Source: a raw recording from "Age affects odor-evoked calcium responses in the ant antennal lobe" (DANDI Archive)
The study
The authors image odour responses in the antennal lobe of living clonal raider ants (Ooceraea biroi) and ask whether odour coding differs between young, nurse-like ants (about two weeks) and older, forager-like ants (about two months). Ants receive one of five general odorants, one of two alarm pheromones, or paraffin oil solvent.

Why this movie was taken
It is one of many recordings across ants, ages and odours, not chosen for what it shows. A 20-day-old worker (line B; ie1-DsRed, ObirOrco-QF2, 15xQUAS-GCaMP6s) gets 48% 4-methyl-3-heptanol, an alarm pheromone, triggered from 2.4 to 7.4 s. Two-photon GCaMP6s reports calcium in Orco-positive olfactory sensory axons in the glomeruli. Right lobe; up is lateral, right anterior, though the picture may be rotated or mirrored. Top row: mean of 4 planes, 25-70 µm deep; bottom: mean of 4 planes, 85-130 µm; other depths are missed. Left: fluorescence, contrast set per row. Right: dF/F against the first 3 volumes (dark grey none, brighter a rise, black a fall), smoothed. 40 volumes, 1.21 s apart, 0-47.18 s; 0.385 µm per pixel. Planes are aligned in x and y only; depth shifts can cause flicker or mottling, and bleaching slow dimming.

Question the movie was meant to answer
Does calcium in the glomeruli change around the odour, and if so where, when and for how long?

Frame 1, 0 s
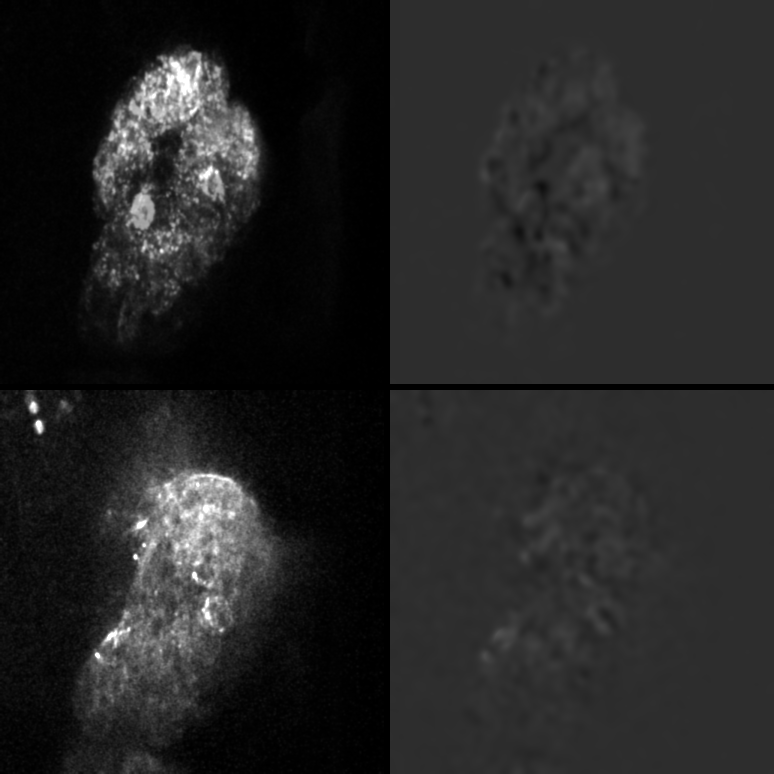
The antennal lobe is the ant's first olfactory relay, where axons of sensory neurons from the antenna end in glomeruli and synapse onto projection neurons and local interneurons. Each Orco-positive neuron generally uses one chosen odorant receptor together with Orco as an odour-gated cation channel, and neurons sharing a receptor converge on one glomerulus, so an odour becomes a spatial pattern of active glomeruli. Here GCaMP6s sits only in those sensory axons, so a rise would report calcium entering the terminals as spikes arrive, the step that drives transmitter release. In about two seconds the ant gets 4-methyl-3-heptanol, an alarm pheromone; other work in this species finds that alarm pheromones activate only a few glomeruli.

The lobe is now at rest. Resting GCaMP6s fills the densely packed terminals in the shallow planes, including two compact, strongly labelled patches that are probably single glomeruli, around a dim core probably poor in sensory axons. Deeper terminals look more diffuse, partly from scattering. The dF/F stays near zero, with only fine light and dark mottling, as expected because this volume belongs to its own baseline. Strong resting fluorescence reflects axon density and indicator level as well as calcium, so it does not predict which glomeruli will respond.

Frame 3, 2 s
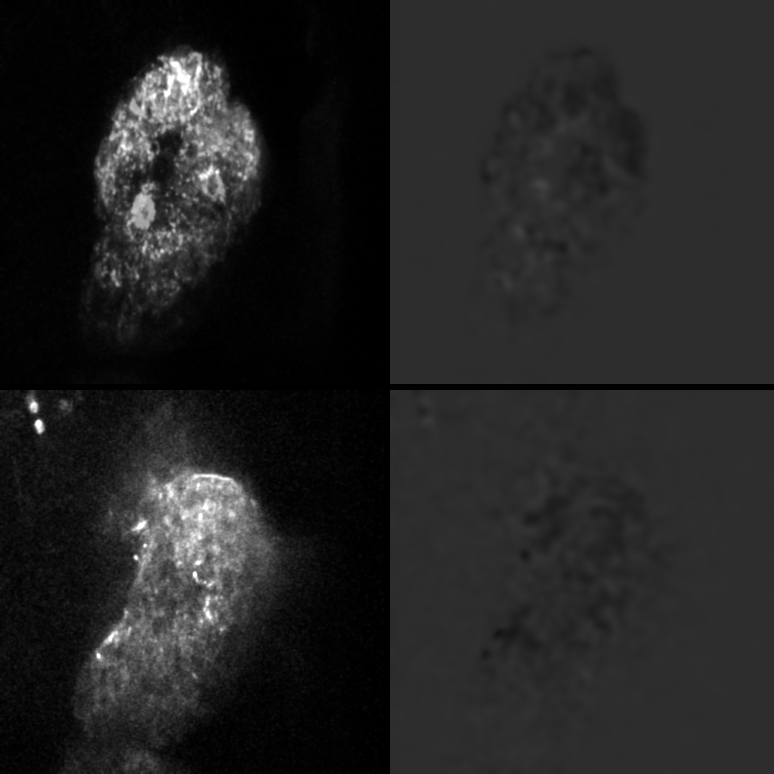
The sensory terminals are still at rest: across the first three volumes no glomerulus in either depth range shows a calcium rise that stands out from the flicker. The lobe reads faintly lighter than baseline in the first volume and faintly darker now, most evenly along the margin next to the shallow top cluster. These three volumes make up the baseline, so their deviations must roughly cancel, and this small drift probably reflects slight depth movement or early bleaching rather than calcium leaving the axons.

The odour is triggered at about this moment, so the lack of a response is expected. The pheromone must still travel to the antenna, cross the cuticle pores and open Orco-containing channels, and spikes must then run down the antennal nerve before terminal calcium builds up. Conduction and channel opening are fast, so odour delivery and GCaMP6s kinetics probably set most of the delay. The quiet terminals give a steady reference, although low ongoing firing could go unseen at this sampling rate.

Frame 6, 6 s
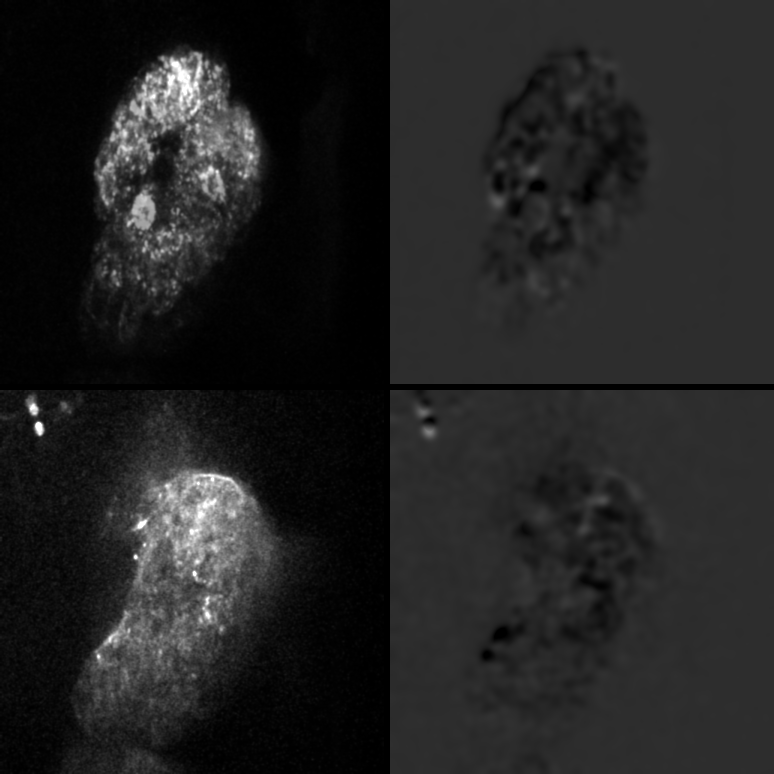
The brain has probably shifted slightly under the microscope, and no glomerulus yet shows a convincing calcium rise, although the odour valve has been triggered for nearly four seconds. The dF/F stays weak through the first half of this interval, then breaks into sharp dark patches with small light partners at the shallow margin. The bright bodies outside the deep lobe show the same paired light and dark edges and have slipped by about 0.5-0.8 µm relative to the aligned lobe, so the tissue is deforming or changing depth in a way that alignment cannot fix. A pheromone response should instead brighten the terminals in place. The two compact shallow patches stay near baseline inside.

Beneath these patches the whole lobe has dimmed smoothly, by 7-8% below baseline in both depth ranges. A loss that even, already under way before the odour, is more like bleaching than falling calcium, though suppressed firing in some axons cannot be excluded. Muscle contraction or haemolymph pumping could move the brain, and the ant may be reacting to the odour, but that is a guess. A small calcium rise could still be hidden by the movement or lie in the unsampled depths.

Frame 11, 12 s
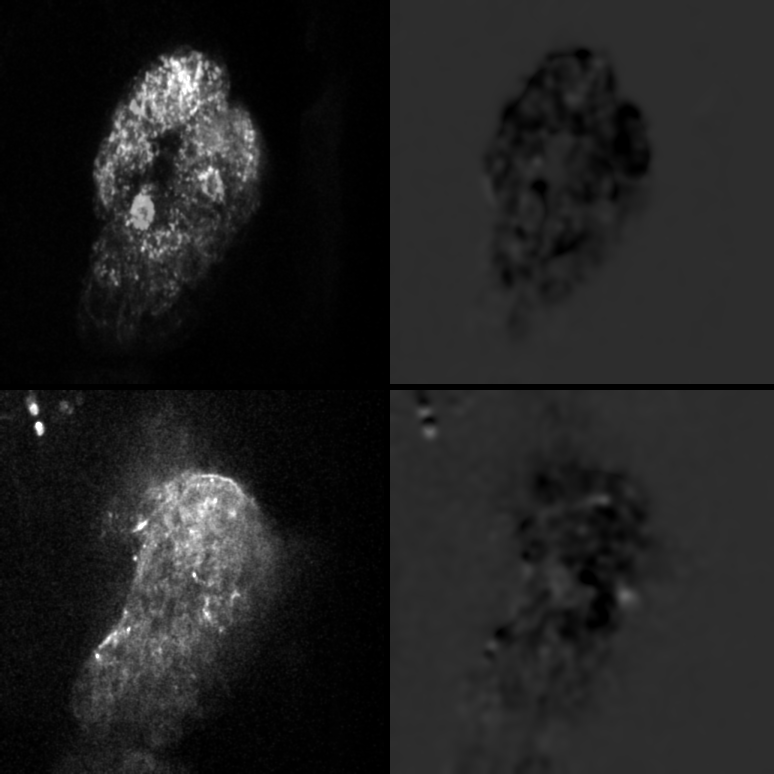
One small group of sensory terminals on the deep anterior flank now responds: their calcium signal is at rest until 8.5 s, appears at 9.7 s and climbs to about 60% above baseline by 12 s. The trigger ended at 7.4 s, so the rise is first seen about seven seconds after it began. The terminals brighten in place as a core about 3 µm wide with a fainter surround, while the bodies outside the lobe had already been displaced by 6 s. That timing favours spikes arriving in the axons of a single glomerulus, or of its edge, over tissue slipping into focus, although a dark patch lies beside it. In other recordings of this species' alarm pheromones only a few glomeruli respond, so one active site fits. In another trial on this ant, 3-hexanone raised terminal calcium by about 4.8 s, so the indicator can report faster input; slower arrival of the pheromone at the antenna, or weak drive to its receptor, probably explains the delay.

Across the rest of the lobe the signal keeps falling. The mottled pattern of 6 s eases, returns at nearly the same spots at 10 s and eases again, which supports small brain movements on top of bleaching. A rounded region on the shallow anterior margin darkens more than its neighbours. Tilt or depth shift probably explains it, but presynaptic inhibition, known in Drosophila (PMC4994068), could also lower terminal calcium.

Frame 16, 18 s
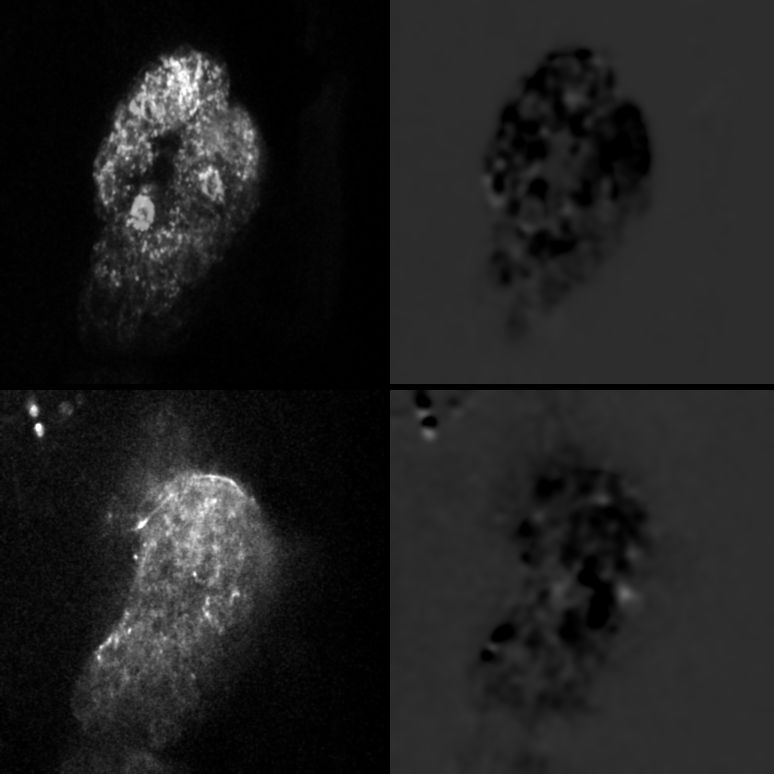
The pheromone response on the deep anterior flank peaks and holds: terminal calcium there reaches about 70% above baseline at 13 s and is still near 60% at 18 s, more than ten seconds after the trigger ended. The response stays at the same small site while its neighbours keep dimming, as expected if one receptor class is driving one glomerulus. Such a plateau outlasts a brief burst. It probably means continued firing while odour lingers around the antenna or on its receptors, stretched by slow GCaMP6s; in Drosophila, sensory axons can also respond beyond the end of an odour (PMC5960692). A much weaker light spot appears lateral to it from about 15 s; it could be a second input or a border coming into focus.

Elsewhere the apparent fall deepens unevenly: it fluctuates until 17 s, then many shallow patches darken together at 18 s, while the anterior margin stays dark throughout. The underlying lobe-wide loss is smooth, about 15-17% by 18 s, and is probably mostly bleaching. Brain movement adds the patches, since the bright bodies outside the deep lobe keep their paired light and dark edges. Reduced firing or presynaptic inhibition could contribute, but the patchy darkening does not clearly map onto whole glomeruli.

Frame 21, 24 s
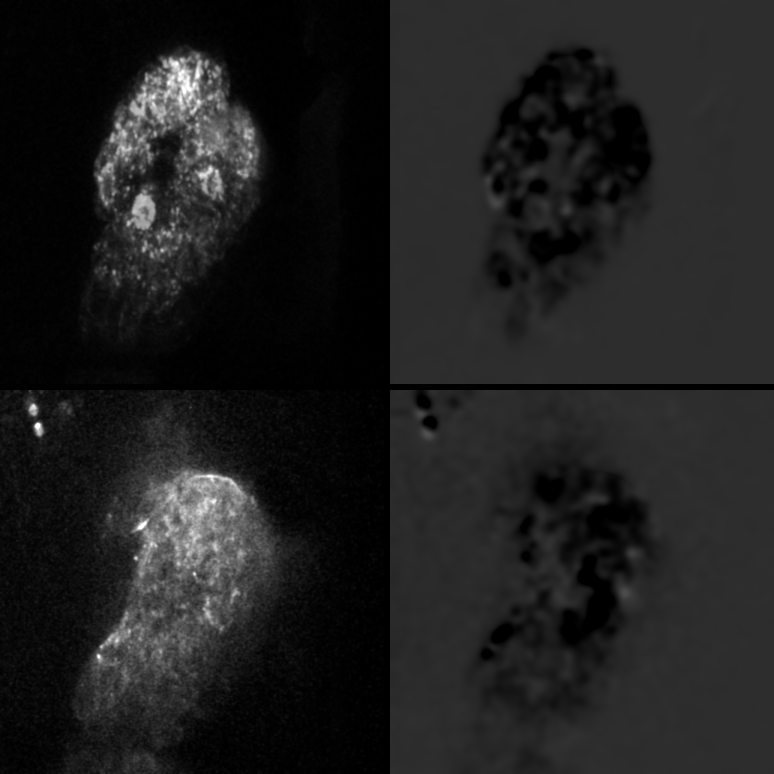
The responding terminals on the deep anterior flank are now recovering: their calcium signal falls from about 55% above baseline at 19 s to about 30% at 24 s, almost 17 seconds after the trigger ended. The decline is gradual and keeps to the same place, as expected while firing wanes, calcium is pumped out of the terminals and GCaMP6s releases it slowly. Adaptation or clearing of the odour from the antenna could end the firing; the movie cannot tell which. The weak light spot lateral to it persists and does not share this decline, so it is less likely to be the same kind of response.

The rest of the lobe largely keeps the pattern it reached at 18 s. The dark patches stay at the same sites in both depth ranges, easing slightly at 21 s in parts of the deep lobe, including its lower posterior margin, and returning by 24 s. The two compact shallow patches keep their outlines, so the brain has probably come to rest in a slightly different position, with only small movements on top of slow bleaching. Lasting inhibition of the other axons cannot be excluded, but the fixed, patchy loss gives it little specific support.

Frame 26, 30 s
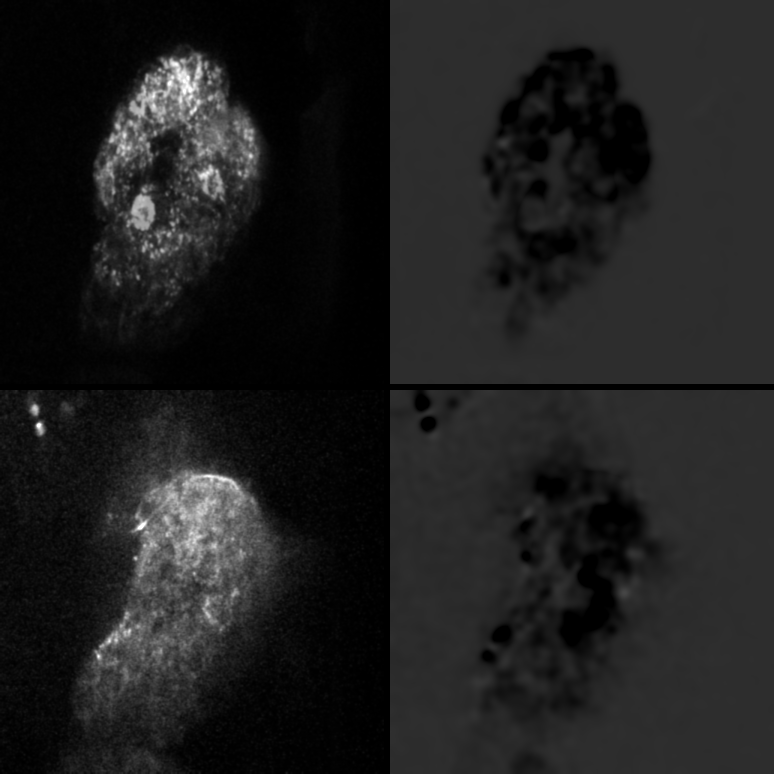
The pheromone response persists at a lower level: the deep anterior terminals stay about 20-40% above baseline through this interval, almost 23 seconds after the trigger ended and about 20 seconds after the rise was first seen. No other group of terminals joins in convincingly. A slow tail in one place suggests lingering odour or slow calcium clearance more than new input, though firing itself is not measured here.

Around it, the lobe largely holds its earlier pattern, with a small redistribution of the apparent loss in the shallow planes: the dark patch medial to the two compact glomerulus-like patches is clear until 29 s and then breaks up by 30 s, while the lateral and anterior terminals stay dark. Such an abrupt, local easing fits another slight brain movement better than axons recovering from inhibition, although recovery cannot be excluded. The deep loss keeps almost the same shape. The bodies outside the deep lobe are now dark with almost no light edge, and so abrupt a change is more likely a depth shift than bleaching.

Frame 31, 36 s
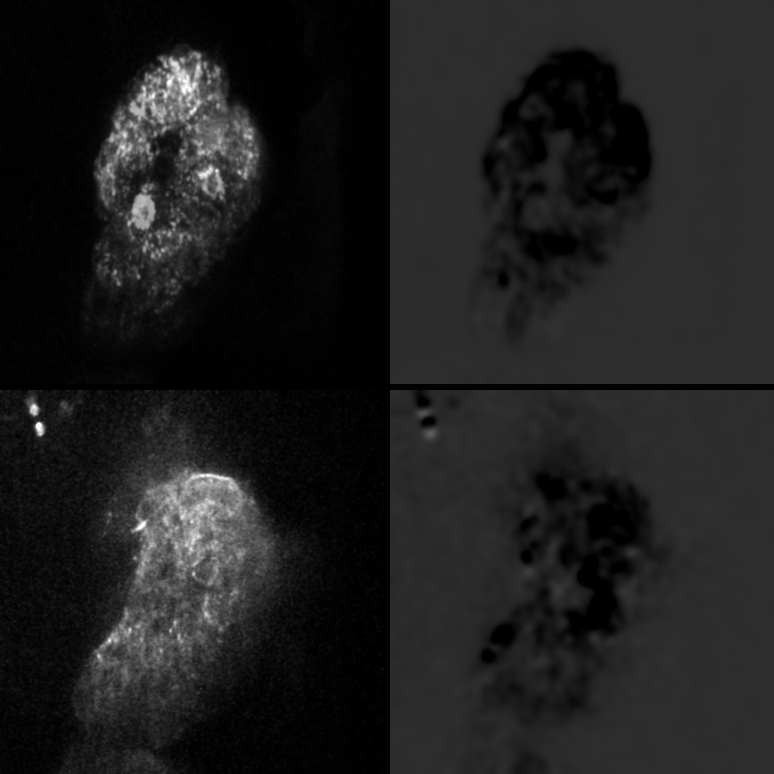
The pheromone response ends in this interval: calcium in the deep anterior terminals falls from just over 20% above baseline at 31 s to within a few per cent of it at 35-36 s. The response was therefore visible for roughly 25 seconds and outlasted the trigger by about 28. Its return to rest argues against a permanent change of slice, because the brain has not gone back to its starting position; local bleaching makes the exact end uncertain.

The brain is again moving slightly. The bodies outside the deep lobe regain their paired light and dark edges by 31 s, so their even darkening at 30 s came mainly from movement. In the shallow planes, the medial dark patch is solid again by 33 to 35 s and eases at 36 s. At 36 s the lateral terminals darken more continuously, while the small dark spots beside the dim core fade. A thin ring also becomes clear inside the deep lobe, probably a glomerulus border or fine trachea entering focus, with no filled dF/F rise within it. These changes favour a different tissue slice over a new pattern of axon activity, although a weak, lasting inhibition could be hidden beneath.

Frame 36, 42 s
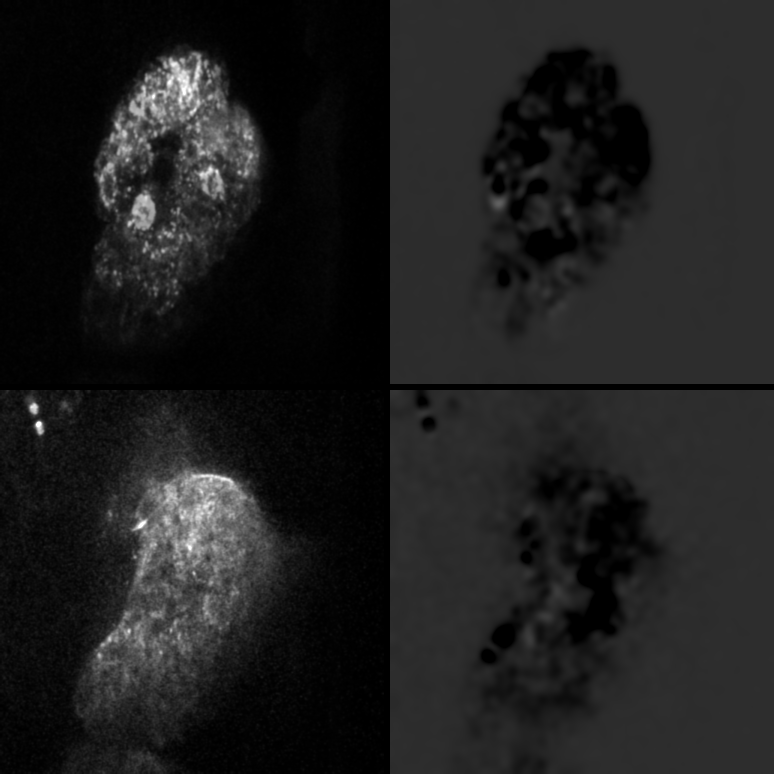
The sensory terminals are quiet again: the deep anterior site that answered the pheromone stays near its resting level, and no new calcium rise appears about 35 seconds after the trigger ended. The brain is probably still moving slightly in depth. In the shallow planes, the apparent loss sharpens into separate dark spots at 38 s, eases by 40 s and sharpens again by 42 s. A small bright spot on the posterior margin comes and goes with it. It lies against the edge of a ring-like terminal cluster, probably a glomerulus, whose outline is clearer at 42 s while the dim core looks darker. This flicker differs from the odour response, which rose once and faded gradually, so a border entering focus is the simpler reading, although a weak local rise is possible.

The thin ring inside the deep lobe has faded by 42 s, which supports a passing change of slice. The outside bodies also lose their light edges by 41 s, while the main deep loss stays in place. The lobe's overall dimming has nearly levelled off, as bleaching would; any lasting inhibition beneath it remains unresolved.

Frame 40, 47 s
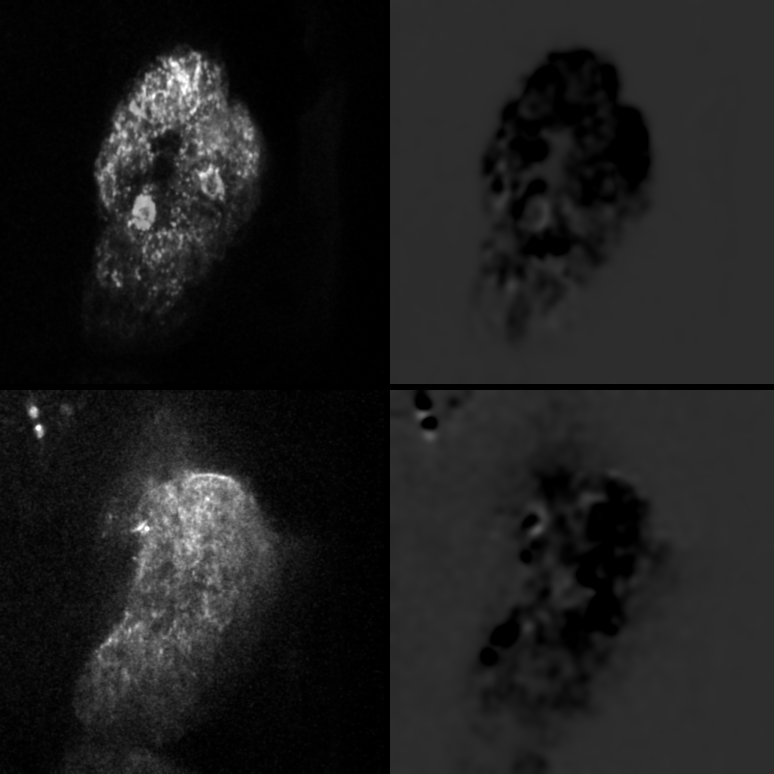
The recording ends with the sensory terminals at rest almost 40 seconds after the trigger ended; the one clear pheromone response, on the deep anterior flank, is over, and its site now dims below baseline with its surroundings. The brain is still moving slightly. The light spot beside the shallow posterior cluster is gone by 44 s and the cluster's ring-like outline softens by 47 s, which favours a border passing through focus over local firing.

In the deep planes, a light arc grows from 46 to 47 s around a dark spot on the posterior margin, where a small, strongly fluorescent structure changes from a streak to a forked shape. The outside bodies regain light edges from 44 s, so movement explains the arc better than late axon activity.

The lobe-wide loss, now about 22-23%, never recovers, and the dark area spreads slightly in the deep lateral-anterior terminals. Bleaching probably explains most of the even loss and displacement the patches; lasting inhibition remains untested. Other responding glomeruli could lie in unsampled depths, or weak responses could be hidden by movement, so one visible site is a lower limit on how many receptor types detect the pheromone.

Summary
Orco-positive sensory neurons carry odour signals from the antenna to glomeruli in the antennal lobe, where their axons synapse onto projection neurons and local interneurons. Spikes open calcium channels in the terminals, so GCaMP6s there reports the sensory input rather than the output of the lobe. The terminals rest near baseline through 2 s, and the pheromone is triggered from 2.4 to 7.4 s. One small site on the deep anterior flank, probably a single glomerulus or its edge, then responds: it is silent at 8.5 s, rises from 9.7 s, peaks about 70% above baseline at 13 s, and fades to near baseline by about 35 s. The rest of the lobe shows no convincing rise. Its fluorescence instead falls smoothly by 22-23%, probably mostly bleaching. From about 5 s slight displacement adds dark patches, paired edges on bodies outside the lobe, and later light spots, arcs and flicker. Reduced firing or presynaptic inhibition could contribute to the loss.

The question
Yes, calcium changes around the odour, in at least one place: terminals on the deep anterior flank, from 9.7 s to about 35 s, at a core about 3 µm wide with a fainter surround of about 8 µm. Three things favour a response over movement. The rise begins after the main displacement and ends without the tissue moving back; its rise and fall are gradual; and the same ant's other trial with this pheromone shows a rise at the same site, beginning in the same volume and with a similar time course. Two other ants given the pheromone also show one or two small deep spots, starting at about 7-8.5 s. 3-hexanone in this ant instead activates most of the lobe from about 4.8 s, so the quiet of other glomeruli here is not a failure of the indicator. A weak lateral spot from about 15 s is uncertain. Whether calcium falls elsewhere is unresolved, and weak responses or glomeruli in unsampled depths could be missed. No solvent recording was compared.

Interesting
First, the response is late and long: it is first seen about seven seconds after the trigger began and lasts about 25 s. Slow arrival and clearing of the pheromone is my preferred explanation; a response to odour offset or slow adaptation are alternatives. Measuring odour at the antenna with a photoionisation detector, together with pulses of different lengths, would separate them. The late start is clear, its cause is not.

Second, one site dominates for a compound that by itself triggers alarm behaviour in this species (PMC9941220). A dedicated line from one receptor to one glomerulus would suit an urgent signal, but unsampled depths limit the claim. Full-depth imaging and silencing that glomerulus would test it.

Third, the shallow anterior terminals lose more signal than the lobe average, about 35% against 23% by the end. This could reflect tilt, uneven bleaching or lasting presynaptic inhibition. The pattern is clear but inhibition is uncertain. A calcium-insensitive second fluorophore in the same axons, full-depth registration and GABA-receptor block would help separate these.

